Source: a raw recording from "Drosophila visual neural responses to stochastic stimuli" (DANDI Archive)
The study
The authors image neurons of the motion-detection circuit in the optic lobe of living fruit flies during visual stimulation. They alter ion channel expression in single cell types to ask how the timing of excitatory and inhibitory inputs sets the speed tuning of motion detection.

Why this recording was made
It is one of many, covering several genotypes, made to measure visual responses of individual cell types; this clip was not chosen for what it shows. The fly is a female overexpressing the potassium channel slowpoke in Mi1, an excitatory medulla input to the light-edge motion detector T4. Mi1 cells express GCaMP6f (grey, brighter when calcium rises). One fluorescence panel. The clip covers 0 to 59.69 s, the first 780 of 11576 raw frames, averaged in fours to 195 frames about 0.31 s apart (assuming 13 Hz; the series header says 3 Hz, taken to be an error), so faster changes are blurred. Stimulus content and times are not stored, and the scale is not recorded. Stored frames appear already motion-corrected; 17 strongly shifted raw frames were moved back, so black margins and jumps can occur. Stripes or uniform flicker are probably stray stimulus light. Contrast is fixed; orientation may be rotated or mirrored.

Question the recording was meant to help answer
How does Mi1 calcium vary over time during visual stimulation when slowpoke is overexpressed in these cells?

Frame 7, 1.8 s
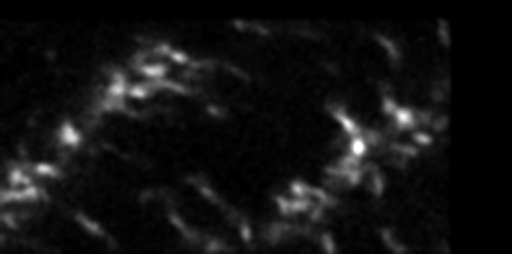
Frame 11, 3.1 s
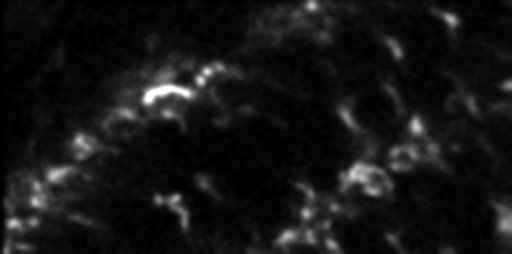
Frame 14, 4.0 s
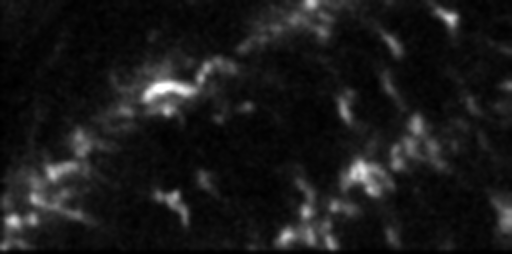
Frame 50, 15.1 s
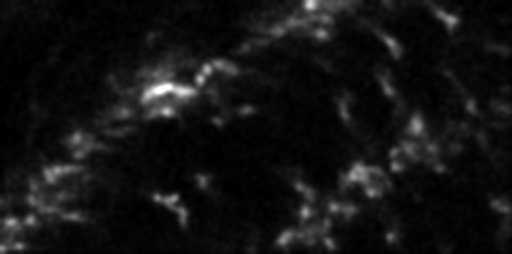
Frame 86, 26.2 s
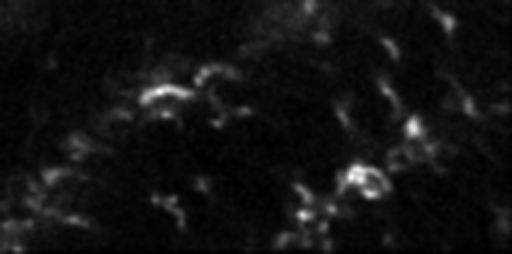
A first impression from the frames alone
A neurite in the Mi1-labelled tissue has opposite polarity and looks strongest just after light-off. Seen: the branched neurite is faint late in or during light (4.9, 16.9, 20.3, 25.5, 28.9 s) and bright in the dark, strikingly so soon after offset (6.8, 18.5, 27.1, 30.5 s). By 32.3-32.9 s, in continued darkness, it is dimmer than at 30.5 s. This suggests an OFF rebound that relaxes, as well as release from suppression. The first moving sweep (40.9 s) barely changes it while neighbouring arbors flare, so its sensitivity may differ from theirs. Known: Mi1 is an ON cell. Inference: it could be an off-target OFF cell, an Mi1 branch dominated by surround inhibition, or a process moved through focus by a flash-locked shift. Its outline also changes slightly with the section, so focus is a real rival.

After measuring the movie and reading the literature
A fine nerve branch brightens when lights go off
In one fly brain labelled for neurons that respond to light turning on, a single thin branch dimmed during seven of seven light flashes and brightened briefly after each, but which cell it belongs to and why it does so are untested.

Untested first: there is no red marker, stack, receptive-field map or stimulus log, so neither the cell nor the mechanism behind this signal can be established here. It is one neurite in one fly.

Mi1 neurons are ON cells whose calcium rises with light and returns to baseline afterwards (PMC13211874). Through the seven flashes that open this clip, the second arbor band obeys that rule. A thin branched neurite between the two bands does the reverse. It is dimmer in light in seven of seven cycles, weakly so in one (ratio 0.91), and about half as bright in cycles four to six. It dims to a trough 0.6-0.9 s after light onset, partly recovers in light, peaks about 0.5-0.8 s after light-off, and sags before the next flash; early dark exceeds late dark in seven of seven. So the OFF transient is seen. Simple tonic release is not the main pattern.

Movement through focus is the serious rival. A small light-locked shift exists, and a regression that includes field components removes the light effect, although those components also carry the visual responses. Matching frames is fairer. With near-identical neurite outline, light frames are at 0.74 of their dark partners (median, 14 of 14 below 1), from all seven cycles; the same matching between dark frames never falls that low (0 of 22). The nearest neighbour shows no consistent dimming. Depth change that leaves the outline intact is still possible, and I put focus as sole cause at about 20%.

The fall after the last flash, to 0.53 of its early value, is one event. By then the section had left its flash-block state and the neurite outline was drifting, and another dark-preferring strip fell alike, so this is weak support only. During both moving sweeps the neurite rises, about 1 s and one frame after the second band peaks; it is not inverted there. The reader's remark that the first sweep barely changes it is roughly right at that moment but not for the second.

The plainest guess is an OFF-type cell caught by the driver, since Tm9 and L2 show this sign; a surround-dominated Mi1 process remains possible. The channel manipulation cannot be credited: five other movies have no clear flash block and the search in them is insensitive. The source paper could not be opened. Averaging and excerpting cannot invert a 2 s phase, but residual depth motion could contribute.

Decisive test: trace the neurite to its soma with a calcium-insensitive marker, and compare small-spot with full-field responses. An OFF centre means another cell type; an ON centre with inverted full-field response means surround control.

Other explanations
Flash-locked motion or focus as sole cause: about 20%; as a partial contributor, likely. For: global y shift -0.96 px in light v +1.13 px in dark; arch centroid moves about 3 px; one field component correlates 0.77 with light and, when included, removes the light term (ratio 0.62 to 0.98), though it is collinear with light and contains the visual responses. After the last flash the field is already less like the flash block (0.789 v 0.860 +/- 0.038) and the neurite shape drifts further (0.951 to 0.925; block 0.965 +/- 0.012), so that decay is only weak evidence. A nearby dark-preferring strip at (90,148) falls alike (0.55) and correlates 0.86 with the neurite: a shared signal or a shared shift. Against: matched-frame results; the nearest neighbour, 'twin' at (203,183), has no consistent sign (below 1 in 4 of 7 cycles, 0.91-1.23); in the flash-free stretch intensity does not follow shape or field similarity (r 0.10 and -0.15).
Tonic release from suppression as the main account: about 10%. Against: early-dark peak in 7 of 7 and partial recovery during light. The low floor after the last flash fits too, but with the section caveat.
Stray light or subtraction: below 3%; glow has the opposite sign.
Bleaching or drift: cannot give 4 s cycles, may explain the falling gain.
'Loop' and 'dot' (L/D 0.44-0.51 and 0.30-0.49 in 7 of 7) are dark-preferring but sustained; focus and tonic OFF cannot be separated for them.

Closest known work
PMC13211874 (opened), nearest: GCaMP6f in Mi1 with full-field flashes gives a transient ON increase, plateau, return to baseline; fast ON and slow OFF subfields; C2 silencing enhances the Mi1 ON peak. Same cell type, indicator and stimulus class. No inverted process in the passages read.
PMC8371135 (opened, passages): Tm9 responds positively to OFF and negatively to ON full-field flashes. Same sign, different cell type.
PMC7485980 (opened, passages): L2 calcium rises in dark, falls in light. Same sign, different cell.
PMC6079023 (opened, passages): Mi1 depolarises to light increase, hyperpolarises to decrease. Opposite sign to this neurite.
PMC10030108 (opening only): GAL4 expression resource, not checked for the Mi1 driver.
Left as new: one process with inverted flash polarity in one Mi1-labelled recording; no new principle.

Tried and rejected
Regression on field components plus light: cannot decide, and taken literally goes against the reading. Anticorrelation map as a detector in other movies: insensitive. First alignment script failed and was rewritten. Neurite centroid in stored coordinates does not separate light from dark (203.0,175.1 v 202.9,173.7) although the arch does. My first claim that the section was almost constant after the last flash was narrowed after a check. Averaging four raw frames (0.31 s) blurs the kinetics but cannot invert a 2 s phase; two-dimensional projection plays no part (single plane); motion correction of raw frames could leave light-locked shifts, which the local alignment removes in-plane but not in depth. The clip is the first 780 of 11576 frames, so repeatability later is unseen.

